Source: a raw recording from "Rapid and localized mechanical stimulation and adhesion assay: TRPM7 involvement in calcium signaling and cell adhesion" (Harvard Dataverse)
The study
The authors vibrate the soft gel beside single human umbilical vein endothelial cells (HUVECs) with a glass probe and follow intracellular calcium, on gels with different coatings and after siRNA against the ion channel TRPM7 or non-targeting siRNA.

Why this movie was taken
It is one of many recordings, here from the gel-coating series, in the fully coated control condition (20 kPa polyacrylamide, Sulfo-SANPAH crosslinker, full fibronectin, no siRNA; 37 °C). It was not chosen for what it shows. Left: DIC. Right: same field, YPet/ECFP ratio of the Cameleon calcium sensor (higher = more calcium): blue 1.5 or less, cyan 2.0, green 2.7, yellow 3.7, red 5 or more. Brightness follows sensor fluorescence; colour in dim areas is unreliable. 40x widefield, about 0.4 µm per pixel (inferred). 17 uneven frames: 0 to 150 s every 30 s, then 236 to 299 s every 5 to 11 s, then every 30 s to 389 s. The stimulus (about 207 Hz, probe 6 µm from the cell edge per the paper) fell in the pause between frames 6 and 7; it is not filmed and the probe position is not logged. Channels smoothed and background-subtracted; no bleach or drift correction.

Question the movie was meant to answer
Does the calcium ratio in this cell differ before and after the vibration, and if so when and where?

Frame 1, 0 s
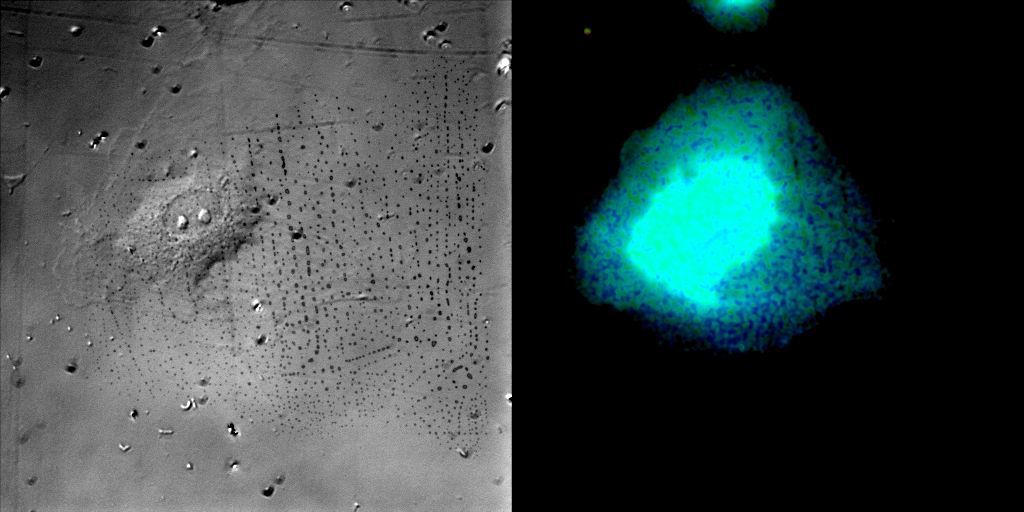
A single human endothelial cell is at rest, holding its cytosolic calcium low and even while spread on a soft gel through fibronectin. From other work, endothelial cells keep resting calcium near 100 nM because pumps in the plasma membrane and endoplasmic reticulum remove it against steep gradients. Opening channels in either membrane therefore raises it within seconds. Integrins bound to fibronectin link the gel to actin, so vibrating the gel should strain adhesions, cytoskeleton and membrane. The experiment asks whether that pull opens a calcium path, with TRPM7 as the study's candidate channel.

The Cameleon sensor reports this because calcium-bound calmodulin folds onto its partner peptide, bringing ECFP and YPet together and raising the ratio. The thick cell body, which holds the nucleus with two prominent nucleoli and a granular, organelle-rich surround, sits near a ratio of 2 with no local hot spot or wave. The broad, thin lamella around it contains little sensor per area, so its speckled ratio is mostly noise and cannot be read as calcium microdomains. A neighbouring cell, cut off by the edge of the field, has a similar ratio. The spread shape and flat ratio suggest a healthy, unstimulated cell, but one frame cannot exclude spontaneous oscillations; the next frames before the stimulus will test that.

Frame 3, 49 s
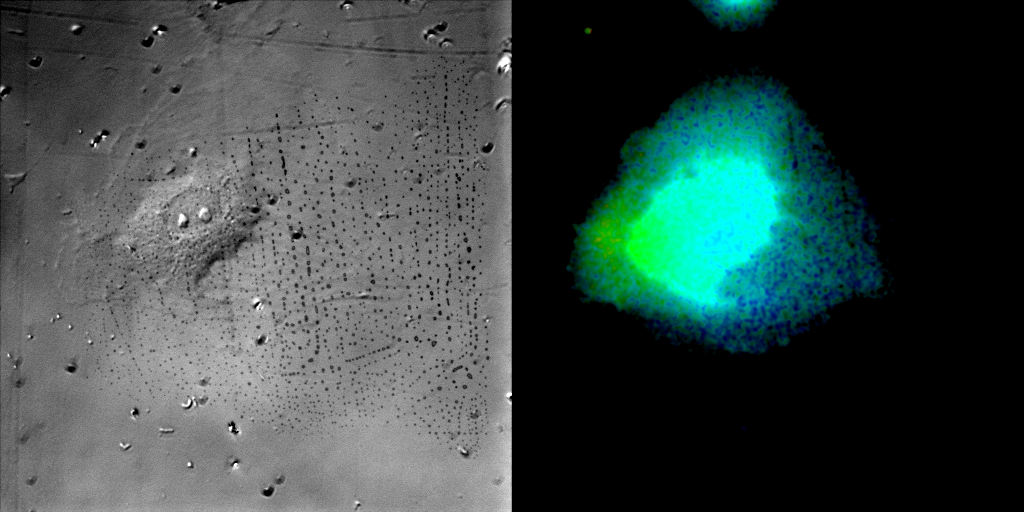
The cell generates a calcium rise of its own, well before any vibration. In the second frame (30 s) it is still at rest, apart from a faint spot near 2.2 at the edge of the body facing the broad lamella. In the third (60 s by the recording schedule, not 49 s) the opposite flank has climbed. The ratio averages about 2.5 in the lamella there, peaking near 2.9, and about 2.4 in the adjoining end of the body, falling to about 2.1 across the nucleus. The broad lamella and the neighbour remain at rest. Although the lamella is noisy, this rise is coherent and continues into the sensor-rich body, so it is real.

The gradient suggests calcium entering or being released at that flank and spreading inward. Probably IP3 receptors are releasing ER calcium, perhaps triggered by local influx; the ratio cannot separate them. Endothelial waves typically cross a cell within seconds, so this could be a wave caught in flight or a local rise that dies out. Another cell in the same dish also raised calcium at one edge before any stimulus, so such activity is not peculiar to this cell. The oscillations left open earlier are now likelier, so any later rise needs comparison with this spontaneous activity.

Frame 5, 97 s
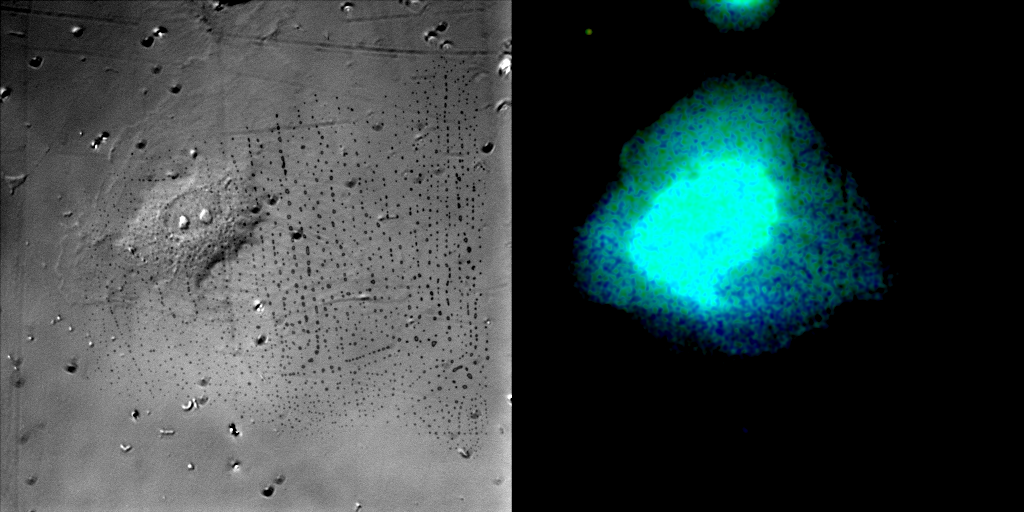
The cell has cleared its spontaneous calcium rise and returned to rest. By the next frame (90 s by the schedule), the raised flank and the adjoining end of the cell body are already back near a ratio of 2, and at 120 s the whole body is about that level. Clearance within 30 s means the source closed and removal won, probably through SERCA pumps refilling the ER and plasma-membrane pumps and exchangers exporting calcium.

At 90 s a small spot on the opposite edge of the body, facing the broad lamella, reaches about 2.3, and it has largely settled by 120 s. It could be the tail of a wave that crossed between frames. But the same spot was faintly raised at 30 s, before the other flank fired, and the body between them is at rest, so a second, weaker release or entry site is likelier. The neighbour stays at rest, and the cell shows no visible contraction or retraction. The cell is therefore viable and able to recover, but one clear transient does not establish a rhythm; a brief local rise after vibration could not by itself be credited to the stimulus.

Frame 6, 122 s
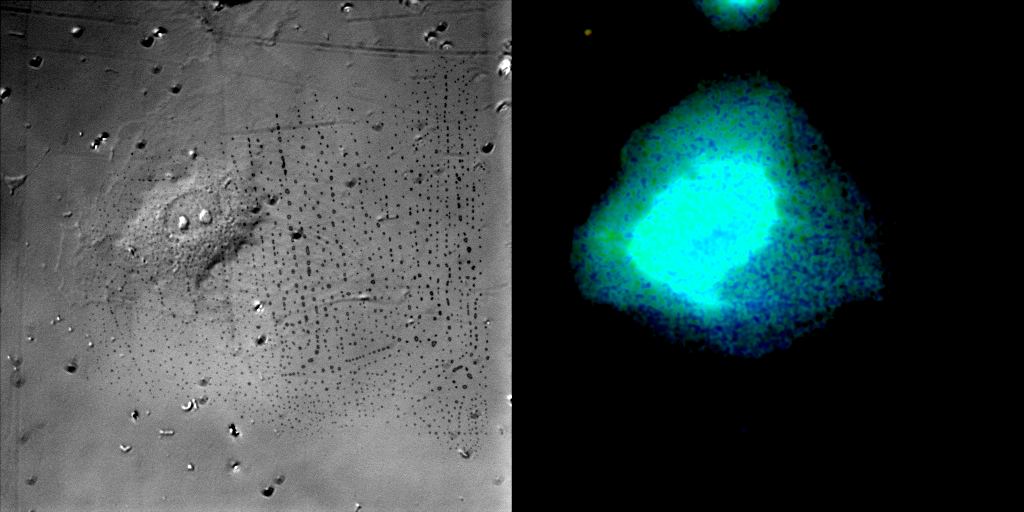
The cell seems to be raising calcium weakly again at the flank where its spontaneous rise appeared. In this last frame before the vibration (150 s by the schedule), a patch of lamella just beyond that end of the cell body reaches about 2.3, and the lamella around it averages nearly 2.1, against about 1.9 when quiet. The adjoining edge of the body is at most slightly above 2, while the nucleus, far lamella and neighbour stay at rest. This lamella is noisy, but its average held steady in the quiet frames and the patch sits where the first rise peaked, so a small real rise is likely.

A second rise at one site would suggest an excitable spot, perhaps clustered IP3 receptors or a leaky adhesion-rich membrane. Whether it is starting, fading or staying local is unknown at 30 s sampling. Cell shape is unchanged. The pre-stimulus baseline is therefore not quiet at this flank or, from the fainter spot at 30 and 90 s, at the opposite edge of the body, so a later rise from either side could be spontaneous.

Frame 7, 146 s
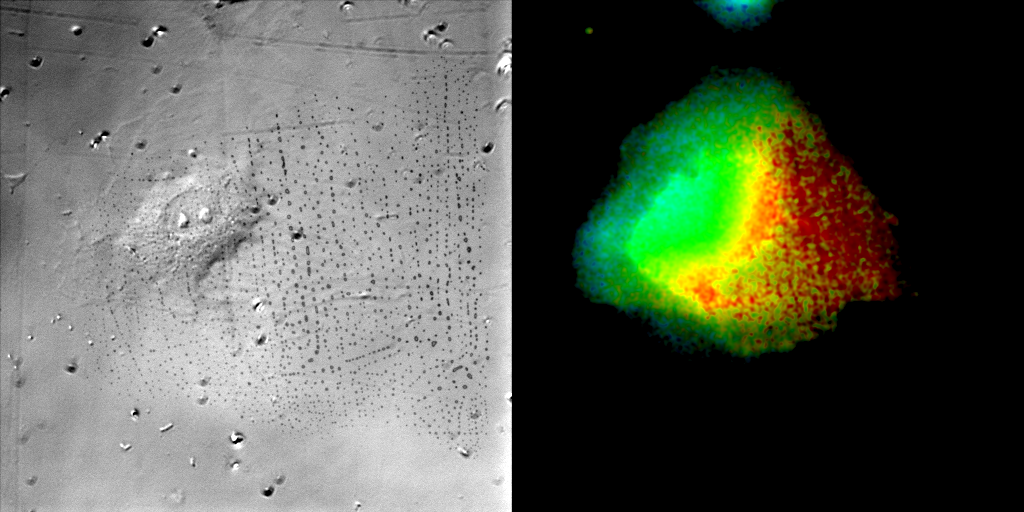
The cell now has a calcium rise far larger than its spontaneous one and coming from the opposite side. This is the first frame after the unfilmed vibration (236 s by the schedule). The broad lamella that stayed at rest earlier averages at least 4.5, much of it at the top of the scale. The ratio falls through the adjoining edge of the body, at about 4, to about 2.5 at its far end, while the flank that fired before vibration is only slightly raised, near 2.3.

A gradient this steep needs a recent or continuing source, since diffusion and pumps would flatten it. Probably strained channels, with TRPM7 a candidate, admit calcium into this lamella, where high surface-to-volume ratio magnifies influx; ER release may amplify it. In earlier work on vibrated HUVECs, chelating external calcium abolished most responses (PMC3203865), which favours entry as the trigger.

The timing, size and extent make vibration the likelier cause, and two of three other fully coated cells also show a new edge rise in their first frame after the pause. But the third, from this dish, reached a similar local ratio spontaneously and then did not respond, and this cell's own faint spot lay on the side now rising. A spontaneous wave is therefore not excluded, and the probe's side is unknown. The neighbour stays at rest, arguing against an optical shift. The cell remains spread and retains its sensor, so gross rupture is unlikely, though a small membrane tear remains possible.

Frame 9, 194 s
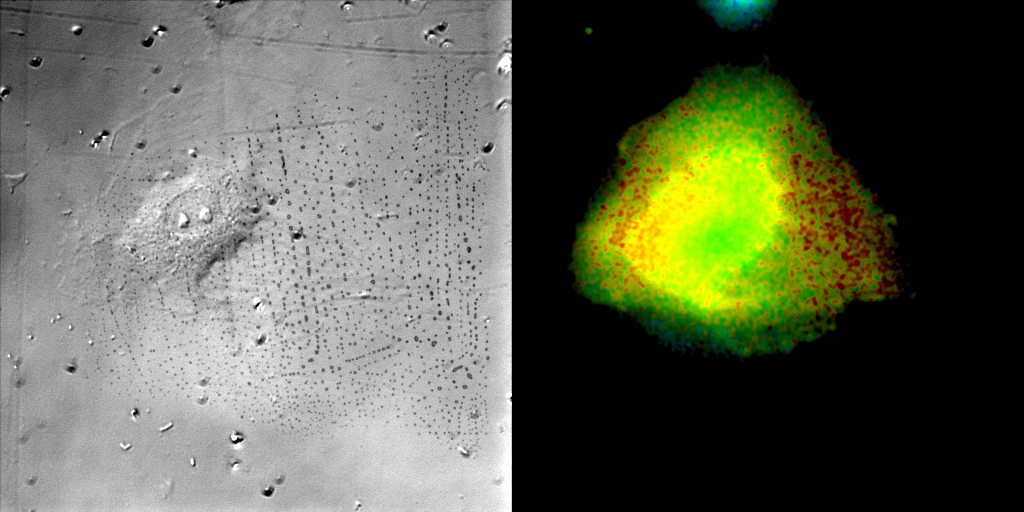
The cell's calcium rise crosses it as a wave and is already being cleared. In the next frame, 5 s later (241 s by the schedule), the far end of the body climbs from about 2.6 to 4.3, exceeding the middle of the body at about 3.6 to 3.9, while the broad lamella still reads about 4.4. If this is one front, it covered roughly 60 µm in 5 s, at least 12 µm/s. Diffusion from the broad lamella should weaken with distance, so this far-side peak implies local amplification, probably calcium-primed IP3 receptors releasing ER stores. In earlier work, emptying the ER or blocking phospholipase C kept most vibration responses local (PMC3203865). The peak lies at the flank that fired before vibration, consistent with an excitable site there.

At 247 s the body has fallen to about 3.1 to 3.9, lowest over one edge of the nucleus, and the broad lamella has also dropped, to about 3.9. Removal now outpaces supply, arguing against a large open tear. The earlier gradient was therefore largely a wave in flight, not necessarily a sustained local influx. Its front was only seconds from crossing at 236 s, so the wave through the body probably began late in the pause, though the lamella could have been raised for longer; this is consistent with but not proof of vibration as the trigger. The neighbour remains at rest and the cell's shape is unchanged.

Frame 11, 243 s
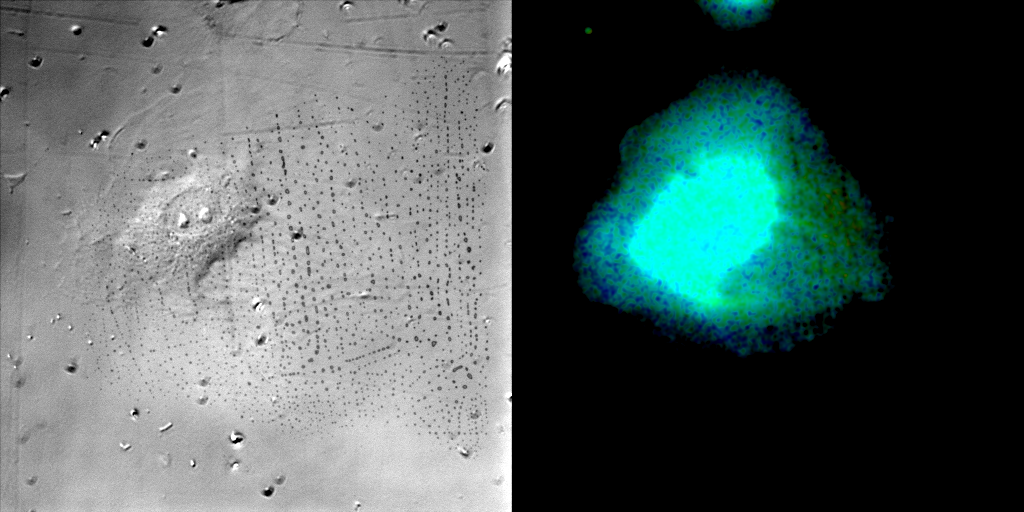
The cell rapidly ends its calcium wave. Within 10 s (247 to 257 s by the schedule), its body falls from about 3.5 to 2.2, losing over nine-tenths of its excess; the next frame, at 267 s, brings it close to its resting ratio of 2. The trough beside the nucleus and the far-flank peak have largely disappeared. Most release channels have therefore probably closed, perhaps because high calcium inhibits IP3 receptors, while SERCA and plasma-membrane pumps clear the remainder. Cameleon also takes time to release calcium, so free calcium may have fallen even faster.

Recovery is uneven: the broad lamella where the rise was first seen averages about 2.5 and then 2.25, with an outer area near 3 and then 2.5, and a nearby strip along the body edge remains slightly raised. The lamella's dim sensor makes this uncertain, but residual influx or slower local clearance there is plausible, so some sustained entry remains possible. The spontaneously active flank is quiet. Near-complete recovery and unchanged spreading weigh further against a lasting tear, and the neighbour stays at rest.

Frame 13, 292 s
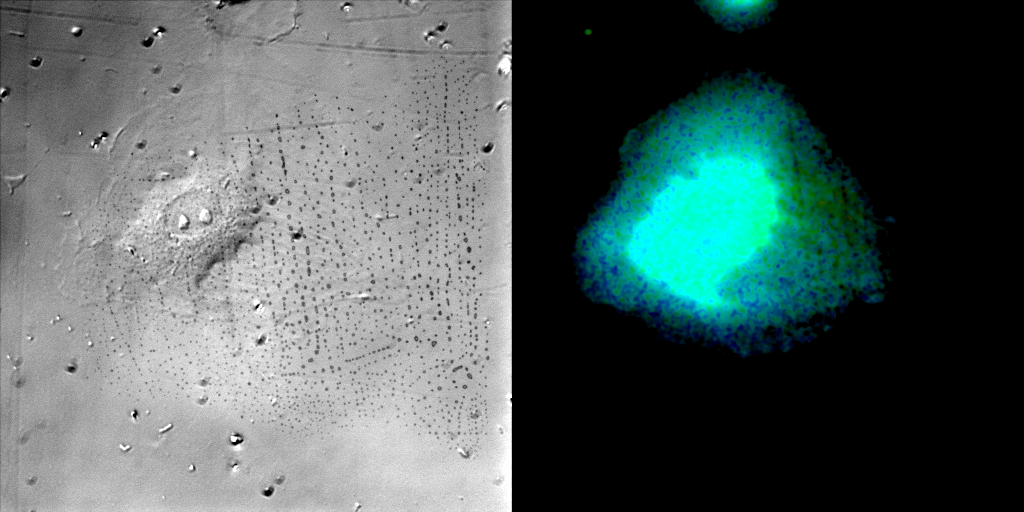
The cell has nearly finished restoring resting calcium, leaving the broad lamella as the main exception. By the schedule these two steps take 22 s (to 278 and 289 s). First the body settles evenly near a ratio of 2 and the raised strip along its lower edge fades, so that residue was probably the wave's tail being pumped away. The lamella beyond averages about 2.2, with its outer area near 2.5, and declines little.

Sensor is dim there, but the other thin margins read about 2 or less, and this lamella itself read about 1.95 before the wave, so dimness alone does not readily explain the excess. Weak continuing entry, perhaps through strained or store-operated channels, or slower local removal could sustain it.

In the current frame a small spot on the body edge facing that lamella edges up to about 2.25, with the rest barely higher. It exceeds the variation elsewhere in the body and lies where a similar spot appeared at 90 s, so it is probably a small local source rather than the start of a second wave. The earlier active flank and the neighbour stay at rest, and the cell's spreading is unchanged.

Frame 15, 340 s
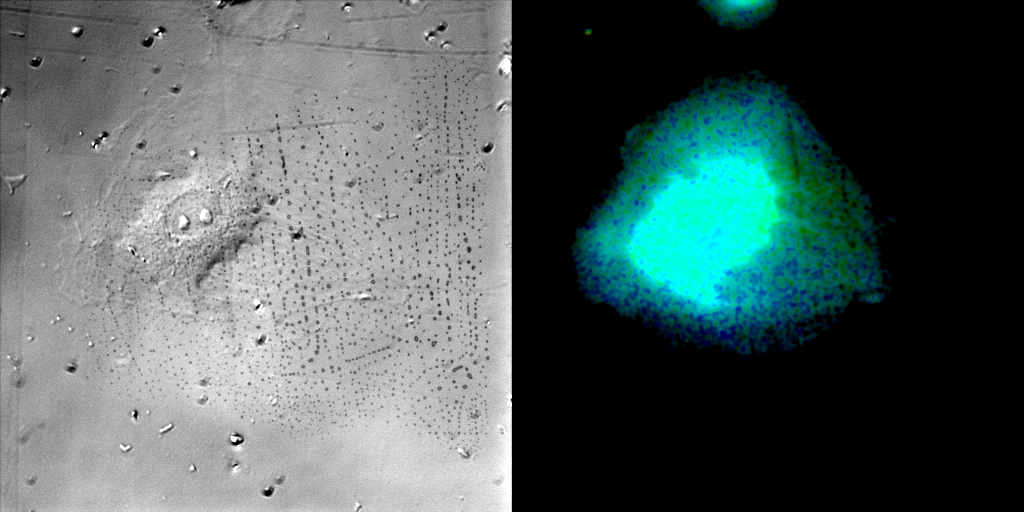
The cell's body has settled at its resting calcium level, except for the small spot at the edge facing the broad lamella, which persists without growing into a second wave. By the schedule, the frames fall at 299 and 329 s. The spot holds near 2.2, peaking at about 2.3, in both frames while the rest of the body stays near 2. This is the site that was faintly active before vibration, so a weak source there, in the ER or the membrane, has probably resumed rather than appeared anew.

The broad lamella keeps a smaller excess: its lower part is near 2.1, slightly above its own rest, while the part beyond that edge averages about 2.2 to 2.4. A remnant lasting about a minute after the body recovered suggests weak local entry, probably nearly balanced by plasma-membrane pumps and SERCA, although dim sensor keeps this uncertain. The lamella at the flank active before vibration may be marginally raised, within its noise. The neighbour and the cell's spreading are unchanged.

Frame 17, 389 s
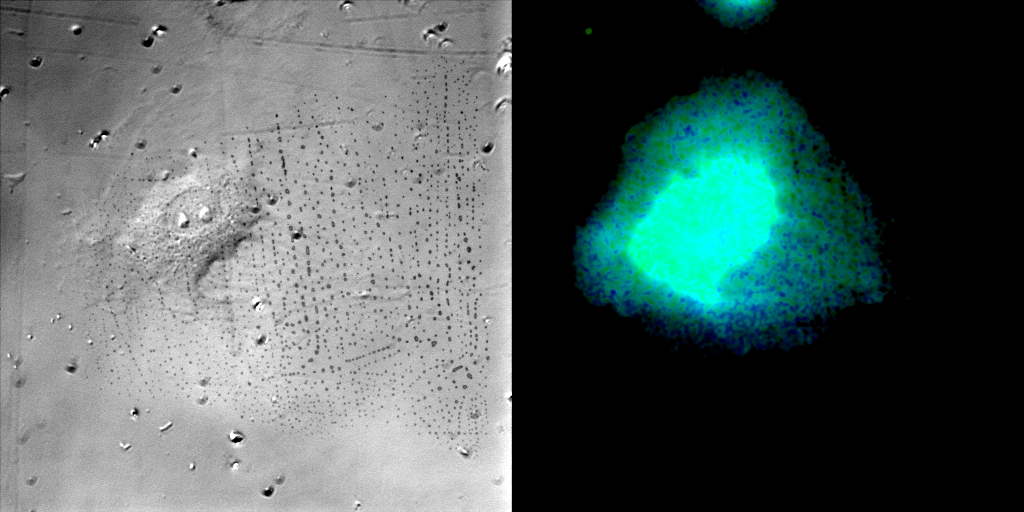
The cell holds its body slightly above resting calcium while the broad lamella loses most of its lingering excess. By the schedule these two steps take about 30 s each. In the first, the body rises almost evenly from about 2 to 2.2, most clearly at the flank active before vibration; in the second it eases slightly, leaving that flank near 2.2 to 2.3. No front or steep gradient appears, so this is not a second wave. Weak ER release is possible, but so is ratio drift or a small focus change.

The lamella's excess first persists toward its outer part, then falls to about 2 to 2.3, near the other margins. Any continuing entry was therefore probably temporary, with pumps now catching up.

Overall, calcium differs mainly as one large, cell-crossing transient after vibration, mostly cleared within about half a minute of its first sighting. It exceeded the local spontaneous rise, but its unfilmed onset and this cell's own activity leave vibration a likely, unproven trigger.

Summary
A spread endothelial cell keeps cytosolic calcium low with pumps in its plasma and ER membranes. Opening channels in either membrane raises it, and the folding Cameleon sensor reports this as a higher ratio. Times follow the recording schedule.

The cell rested near a ratio of 2 at 0 and 30 s. By 60 s one flank had risen spontaneously, averaging about 2.5 and peaking near 2.9; it recovered by 90 s and rose weakly again at 150 s, to about 2.3. A fainter spot on the opposite edge of the body, facing the broad lamella, appeared at 30 and 90 s.

After the unfilmed vibration, at 236 s, the broad lamella averaged at least 4.5. By 241 s the rise had reached the far flank at about 4.3, higher than mid-body (3.6 to 3.9), as expected for a regenerative wave of at least 12 µm/s, probably amplified by ER release. In earlier vibrated HUVECs, cell-wide responses needed external calcium, phospholipase C and filled ER stores (PMC3203865). The body fell from 3.5 at 247 s to about 2.2 at 257 s and was near rest by 267 s, presumably through SERCA and plasma-membrane pumps. The broad lamella kept a small excess (about 2.2, locally 2.3 to 2.5) to 359 s, mostly gone by 389 s. The cell stayed spread throughout.

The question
Yes, the ratio differs, but mainly as a transient. Frames 1 to 6 (0 to 150 s) show rest near 2 plus small, local spontaneous rises. Frame 7 (236 s) shows the large rise in the broad lamella, frame 8 (241 s) its spread to the far flank, and frames 9 to 11 (247 to 267 s) rapid clearance. By 389 s (frame 17) the body is only slightly above its starting ratio, within possible drift.

The movie answers "when and where" partly: onset fell in the 150 to 236 s gap, so latency and starting site are unknown. The neighbour's steadiness argues against an optical shift. Two of three other fully coated cells also show a new edge rise in the first frame after the pause. The third, from the same dish, fired strongly but locally before its stimulus and not after it. Spontaneous activity, an unlogged probe position and a single cell therefore leave vibration a likely but unproven cause.

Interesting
1. Two sites recur. The flank active at 60 s, and weakly at 150 s, peaks again in the later wave; a small spot on the body edge facing the broad lamella is raised at 30 and 90 s and again at 289 to 329 s. They may hold excitable clusters of IP3 receptors or leaky membrane. I am confident of the 60 s rise and moderately confident of the recurring spot. Long, fast imaging of unstimulated cells, with IP3-receptor labelling or block, would test this.

2. During the wave the far flank exceeds mid-body, where the lowest ratio lies over one edge of the nucleus rather than centred on it. This could mean regenerative release with weaker or earlier-ending calcium there; cell thickness, sensor distribution and nuclear delay might contribute. The pattern is clear, its cause uncertain. Compare nuclear-targeted and cytosolic sensors, with and without thapsigargin-emptied stores.

3. The broad lamella stays raised for over a minute after the body recovered, while other thin margins return to rest. Weak store-operated or strain-activated entry, or slow local export, could sustain it. Confidence is low to moderate because sensor there is dim. A membrane-targeted sensor, calcium removal after the peak, and Orai or TRPM7 inhibitors would separate these.

